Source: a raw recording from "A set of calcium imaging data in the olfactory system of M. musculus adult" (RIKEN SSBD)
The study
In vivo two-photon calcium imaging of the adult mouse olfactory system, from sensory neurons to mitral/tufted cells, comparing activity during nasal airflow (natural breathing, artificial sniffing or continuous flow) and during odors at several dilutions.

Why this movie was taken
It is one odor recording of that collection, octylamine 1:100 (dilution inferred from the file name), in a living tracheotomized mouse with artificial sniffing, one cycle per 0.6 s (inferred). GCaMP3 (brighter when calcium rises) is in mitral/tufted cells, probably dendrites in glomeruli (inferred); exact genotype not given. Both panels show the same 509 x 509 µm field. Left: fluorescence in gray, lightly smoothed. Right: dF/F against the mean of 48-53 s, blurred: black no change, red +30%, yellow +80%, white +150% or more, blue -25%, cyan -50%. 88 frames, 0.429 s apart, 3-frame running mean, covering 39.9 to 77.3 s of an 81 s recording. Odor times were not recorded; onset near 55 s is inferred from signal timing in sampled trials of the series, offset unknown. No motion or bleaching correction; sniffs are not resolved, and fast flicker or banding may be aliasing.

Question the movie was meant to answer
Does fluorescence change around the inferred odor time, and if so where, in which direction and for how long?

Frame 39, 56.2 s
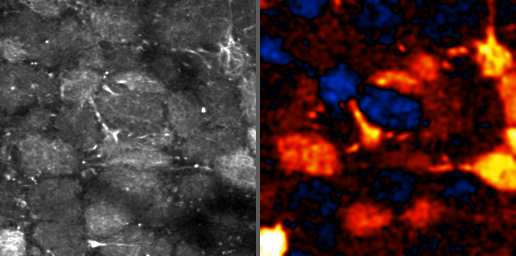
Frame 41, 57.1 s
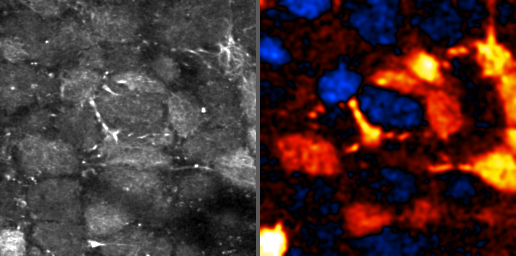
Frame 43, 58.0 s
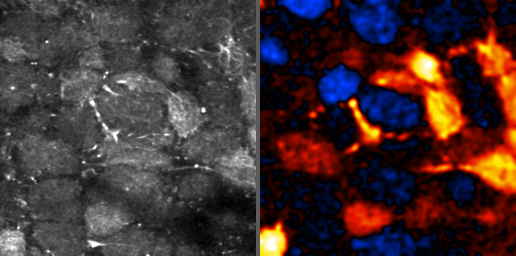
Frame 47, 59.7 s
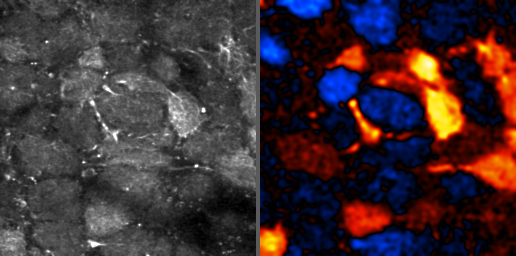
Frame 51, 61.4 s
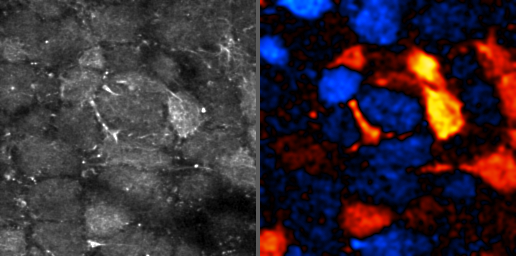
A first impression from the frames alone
Two adjacent late-recruited glomeruli share a slow rise and decay but split at the off step: one stops, the other stays excited for 9 s. Both rise about 1 s or more after the first wave and decline in parallel, from about 70-85% at 61.4 s to about 50% at 67.0 s, with a thin unresponsive strip between them. At 67.4-68.7 s the dark-band patch falls almost to reference. The oval one stays at 45-50% and is still 35-40% up at 77.3 s. GCaMP3 decay cannot explain a difference between neighbors carrying the same sensor. The matched decay during odor suggests similar input, so the split probably reflects a channel-specific property: receptor off-rate or retained odorant, prolonged glutamate release, or self-sustaining external tufted/mitral excitation. The summary says the persistence repeats in the two other octylamine trials.

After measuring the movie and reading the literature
One glomerulus stays excited after the smell ends
In one spot of a mouse olfactory bulb, seen in three trials, one of two neighbouring glomeruli switches off within about 1.3 seconds when the smell apparently stops, while the other stays about half excited until recording ends some 9 seconds later and pulses at the rate expected from the artificial sniffs, which it did not do beforehand.

Not tested, and not testable here: the cause. There is no blank, second odor, valve or airflow trace, sensory-axon or glutamate image, and all three trials come from one field.

What is seen: a small glomerulus in the dark vessel-like band and an oval one beside it both join after the first wave (half-rise 56.5 and 57.4 s, against 55.6 s). At 67.4-68.7 s the small one falls from 0.42 to 0.03 of its peak. The oval goes from 0.61 to 0.51, returns to 0.63 at 69.5 s and is about 0.43 at 76 s. This holds in 3 of 3 trials. Of 17 odor-excited regions, only the oval keeps over half its peak; two others keep 8-15%.

Parts of the first reading fail. The rises are 0.9 s apart, and the decays are not parallel after normalization (tau about 10 and 14 s), so they do not suggest similar input.

Could processing have made it? The movie is an excerpt, a 3-frame mean, with dF/F on a non-zero offset. The mean blurs the off step but cannot hold one region up for 9 s; offset and display change amplitudes, not own-peak fractions; the excerpt hides how the tail ends. Drift, pixel shift, ring and saturation checks are clean. Sampling at 2.3 Hz does fold a 0.6-s sniff to 0.66 Hz, and the running mean passes 19% of it, so the rhythm is an alias of something faster or a real 0.66-Hz signal; its identity as sniffing is inferred.

That rhythm was not in the first reading. In the oval it is 0.03-0.37 gray units before odor and 2.48-2.75 in the tail, above smoothed-noise surrogates in each trial, and up sixfold as a share of brightness. Trial-to-trial phase shifts largely match other rhythmic glomeruli. The silent neighbour lacks it. The gain is found in 1 of 17 odor-excited regions, but also in a nearby patch that rises only after the off step.

The rhythm speaks against a purely self-sustained tail. Continuing sniff-gated input, from retained odorant or slow receptor shut-off, is my best guess (about 50%). Late onset and the patch that gains the rhythm without odor excitation count against it and keep a gain change or release from inhibition alive (about 30%), and off-excitation possible (about 12%).

Prolonged, glomerulus-specific signals after offset are known for mitral/tufted input in mice (PMC8059884) and in fly glomeruli (PMC5960692). A paper on odor afterimages and the source paper could not be read. What is left as new is the off-step split of a neighbouring pair and the sniff-like rhythm that appears with odor and outlasts it: a new case of a known kind.

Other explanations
1) Gain change or release from inhibition (bulbar or sensory; e.g. mGluR or external-tufted depolarization) that lets weak airflow input through. About 30%. FOR: explains late onset, the rhythm appearing only with odor, and the same gain in the late patch. AGAINST: needs seconds of channel-specific excitability; no direct test here.
2) Off-excitation replacing a finished on-response. About 12%. FOR: dip and rebound at 68.7-69.5 s; the late patch rises after 68.7 s and gains the rhythm too. AGAINST: that patch takes seconds to rise, while the oval never falls below half its peak, so the handover would have to be almost exact; the dip could be aliasing.
3) Self-sustained activity independent of the nose. About 5%. AGAINST: the rhythm. It is not excluded as a slow base under a sniff-driven part.
4) Motion, focus, bleaching, neighbour bleed, display scaling. About 3%. AGAINST: checks.
5) Odor still being delivered after 68.7 s. Not testable without valve times; many regions drop together at 67.4-68.7 s in 3 of 3 trials. Residual odorant is its mild form.
6) GCaMP3 kinetics. AGAINST: the neighbour with the same sensor falls in about 1.3 s, including the running mean.

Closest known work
NEAREST OPENED: PMC8059884, mouse mitral/tufted glutamate and calcium imaging. Same: some glomeruli give prolonged signals returning slowly after odor offset; time course differs by glomerulus; glutamate and calcium agree; sniff coherence falls with concentration. Differs and left as new: an adjacent pair split at a common off step after a longer (about 12 s, inferred) odor, and a rhythm at the sniff alias that is absent before odor and strongest after it; not in the passages read.
PMC8578712 (opened): circuit block suggests multisynaptic circuits affect slow patterning more; cites mGluR-mediated prolonged responses (Matsumoto 2009). No such tail in the passages read.
PMC3578271 (opened): off responses in juxtaglomerular cells; other cells.
PMC5960692 (opened): on, off and prolonged responses after 10-s odors in fly glomeruli; same class, other animal.
PMC3610170 (opened): apparent off responses in awake mice from sniff bursts; here sniffing is artificial (inferred).
PMC9352350 (opened): amine odors and putative TAAR glomeruli; nothing on tails found.
PMC5719977, PMC8474650, PMC6397952 (opened): nothing matching found.
PMC3761593 (odor afterimage in bulb): unavailable, known by title only; may already report persistent activity.

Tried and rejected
Drift, 1-px shift, ring, saturation and duplicate frames: none explains the tail. Fine-structure correlation with baseline in an area without strong tail fell from about 0.95 to about 0.90 near odor onset and stayed 0.92-0.94 after, so a slight change is present but does not follow the off step.
Brightness as cause of the rhythm: percent-of-F rhythm still rises about sixfold.
Rhythm unique to the oval: rejected; the late patch gains it too, and others already had it.
Pre-odor correlation of oval and dark patch: 0.39, 0.02, -0.06, uninformative.
Bleed from the dark patch as cause of the dip: rejected; the lower half dips as much.
Leftover tail from an earlier trial: oval pre-odor slope 0.5, 0.1 and -8.2% per 10 s and F0 53.2, 52.1, 49.3; inconclusive, since other ROIs also drift and trial spacing is unknown.
Parallel decay as evidence of similar input: fails after normalization.

